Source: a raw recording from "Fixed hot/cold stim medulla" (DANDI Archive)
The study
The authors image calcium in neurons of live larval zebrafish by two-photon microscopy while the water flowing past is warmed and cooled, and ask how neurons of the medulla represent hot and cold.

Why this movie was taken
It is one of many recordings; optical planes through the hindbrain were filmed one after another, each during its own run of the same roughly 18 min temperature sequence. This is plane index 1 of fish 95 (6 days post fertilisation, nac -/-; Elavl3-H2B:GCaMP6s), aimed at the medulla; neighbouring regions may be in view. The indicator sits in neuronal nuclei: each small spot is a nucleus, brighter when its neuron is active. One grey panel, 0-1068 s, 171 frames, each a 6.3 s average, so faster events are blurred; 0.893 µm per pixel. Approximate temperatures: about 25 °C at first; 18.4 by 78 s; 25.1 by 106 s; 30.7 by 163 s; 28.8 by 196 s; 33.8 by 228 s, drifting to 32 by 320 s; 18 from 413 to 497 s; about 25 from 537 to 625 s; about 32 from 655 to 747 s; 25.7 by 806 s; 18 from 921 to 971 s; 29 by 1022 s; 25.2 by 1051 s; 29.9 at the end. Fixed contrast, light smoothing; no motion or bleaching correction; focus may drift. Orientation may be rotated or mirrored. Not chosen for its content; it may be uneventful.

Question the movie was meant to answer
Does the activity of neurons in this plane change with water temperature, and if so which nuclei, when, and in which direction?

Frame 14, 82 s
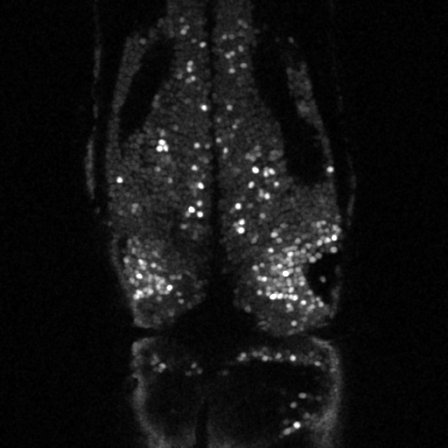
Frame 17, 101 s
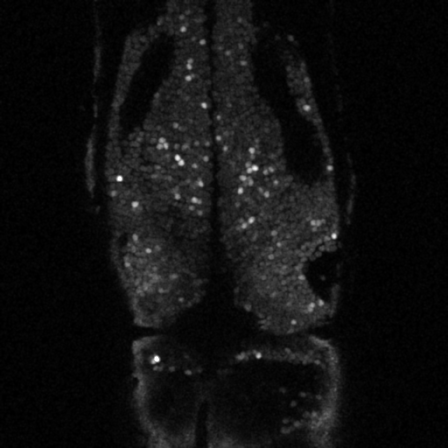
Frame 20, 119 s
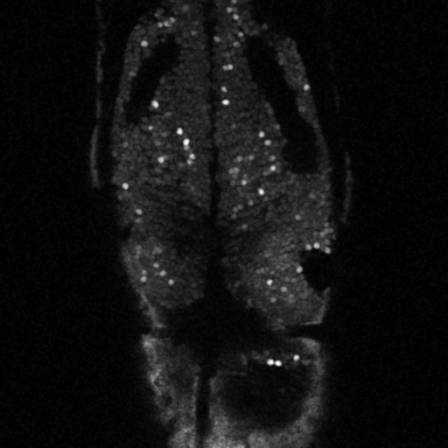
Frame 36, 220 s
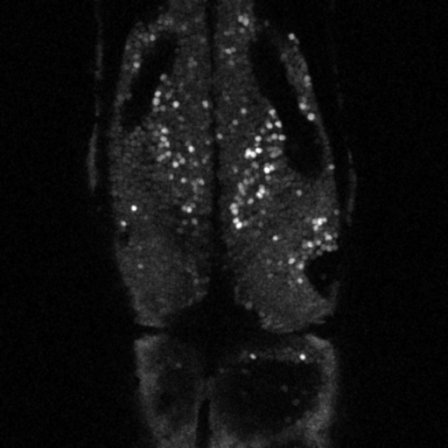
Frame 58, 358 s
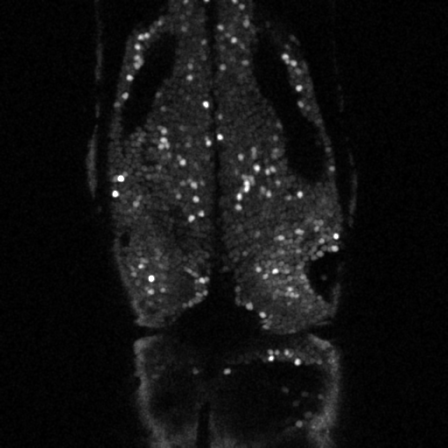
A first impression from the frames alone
Heat-active and cold-active medial cells lie at nearly the same places, so some may signal temperature extremes. Seen: the lower end of the hook-shaped chain in heat (about 214-270 and 660-666 s) lies almost where the cold chain glows at 82, 477 and 974 s. Opposite it, a small group at 214-220 s in heat overlaps the trio's position. Both places are much dimmer at 547 s near 25 °C, although one or two cells near the hook stay lit at 578-635 s. The notes treat these as separate populations. Inference: either the same neurons have a U-shaped response to both extremes (aversion or alarm), or heat and cold neurons are interleaved in one stripe, or the plane cuts two stacked layers. Larval hindbrain neurons are known to be arranged in longitudinal stripes, so stacked or mixed functional types are plausible.

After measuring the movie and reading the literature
Hot and cold cells interleave; one spot shows both
In this one baby zebrafish, medial hindbrain cells that light up in hot water and those that light up in cold water are mostly different neighbours sitting side by side; one spot lights up at both extremes and is dark near 25 °C, but it may be two cells overlapping in depth.

The decisive test, a depth stack through these cells, cannot be run on single-plane movies, and the available substitute partly contradicts a single-neuron reading of the one interesting spot.

The first reader saw heat-lit and cold-lit medial cells at nearly the same places and asked whether neurons signal both extremes. The observation holds. As a general reading the interpretation does not: 19 of 20 strictly selected thermal nuclei in the two strips answer one extreme only, 9 heat and 10 cold.

The main hazard is focus, which moves with water temperature. By the end of each cold plateau (about 475-500 and 970-985 s) focus has returned near that of the 25 °C period while the water is at or near 18 °C, and local registration is good to about a pixel. There, the hook's heat nuclei lie beside separate cold nuclei. On the left, two trio cells are at most 0.05 in heat, the third is weak, and the overlapping heat group is a neighbouring nucleus. The cell still lit at 578-635 s is also a neighbour.

One spot, (238,227), is bright in both long heat periods and both long cold periods and near zero from 22.5 to 29 °C. Plane 3 of the same fish briefly drifts to this depth and repeats the heat half: lit at about 29-32 °C, dark near 25 and 26-28 °C. Its cold half could not be tested, and no other fish supports it.

Against one neuron: in heat the spot flickers with hook cells (r 0.60-0.76), in cold it is smooth and uncorrelated with them; and its cold centre moves 1.5-1.7 px as focus changes, when 9 of 10 control measurements move at most 0.43 px. For one neuron: its cold signal stays strong across planes that bracket the hot plane, with heat and late-cold centres within about a pixel. With a single strict case, chance adjacency is not excluded (about 24%, inferred). I rate one neuron at about 45% and two overlapping cells at about 50%.

What drives the activity is untested. A movement component in heat is plausible, because the heat cells also light in the 998 s burst, but no behaviour was recorded here.

No source paper was found (a check and searches). The nearest paper, PMC10310322, already describes intermingled thermal types and cold-excited hindbrain cells in larval zebrafish; rodent neurons answering both hot and cold are known. What remains is one-nucleus-scale interleaving under real cooling, and one ambiguous dual spot in one fish.

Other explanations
1. U-shaped tuning is the rule here: rejected for this fish and plane; at most 1 (strict) of 20 or 2 (loose) of 24 thermal nuclei. Under 3%.
2. Two nuclei overlapping in depth at (238,227), one heat and one cold: for, depth-dependent shift of the cold centre and an intermediate late-cold centre, heat flicker shared with hook cells but cold signal independent (r 0.60-0.76 against -0.45 to -0.06). Against, cold amplitude does not fall across planes that bracket the hot plane. About 50%.
3. Chance coincidence: a random-shift null gives 2 observed against 0.10-0.28 expected (p 0.003-0.017), but that uses the loose threshold including (238,205); with the single strict spot, an expectation of 0.28 makes one or more matches about 24% likely (inference). Chance adjacency is therefore not excluded and would operate through rival 2.
4. Focus artefact causing the dark 25 °C period: under 5%; late cold and base share focus, yet cells go from lit to dark, and plane 3 is dark near 25 °C.
5. Motor or arousal signal in the heat cells: they flicker together across the midline and some light in the first cooling and in the 998 s burst. About 50% as a component; untestable, no tail record.

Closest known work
Nearest, PMC10310322 (opened in passages): larval zebrafish, nuclear GCaMP6s, laser heat; hindbrain neurons with different temperature receptive fields, including cells excited by colder temperature mainly in hind- and midbrain, mixed heat/swim neurons, and computational classes intermingled. Same: intermingled thermal types in hindbrain. Differs: heat stimulus only, no cooling to 18 °C; no both-extremes cell in the passages read. Left as new: heat and cold nuclei interleaved at one-nucleus scale under real cooling, and one candidate dual spot.
PMC12151342 (opened in passages): thermal sensorimotor feedback and modelled mixed-selectivity neurons over 3 °C; no hot/cold map in the passages.
PMC8687733 (opened in passages): most rat deep dorsal horn wide-dynamic-range neurons answer both noxious hot and noxious cold. Same principle; other species, noxious range.
PMC9946826 (opened in passages): mouse insular neurons broadly tuned to cool and warm, with distinct dynamics for each. Same principle; cortex.
PMC6134141 (opened in passages): zebrafish hindbrain stripes and a medial stripe locked to swimming; supports stripe layout and the motor rival.

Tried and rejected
Whole-frame registration gave a false jump (-11.7 px at frame 66), so shifts were limited and redone locally. Joint Gaussian fits were used to limit neighbour leakage. The whole-plane screen found 2 dual of 249 nuclei with p 0.01, but one of them, (115,194), is dark in the first cooling and bright at 21-28 °C at 345 s and 785-905 s, so it is not U-shaped and that p value is withdrawn. Plane 3's five hits were not counted because cold focus is unmatched. Fish 71 is a different plane with almost no heat cells and is not a valid control. Cells such as (251,155) and (266,171) are lit in hot and cold but also at 25 °C. The centre-shift control went against my first estimate for a single neuron, which I lowered from 55-60% to about 45%. PROCESSING: the 6.3 s averaging and 0.8 px smoothing cannot create cells lit at opposite temperatures, but averaging hides bursts and slow nuclear calcium blurs onsets; a single optical plane with limited depth resolution could merge two nuclei, which is exactly rival 2; display clipping makes cold peaks lower bounds.

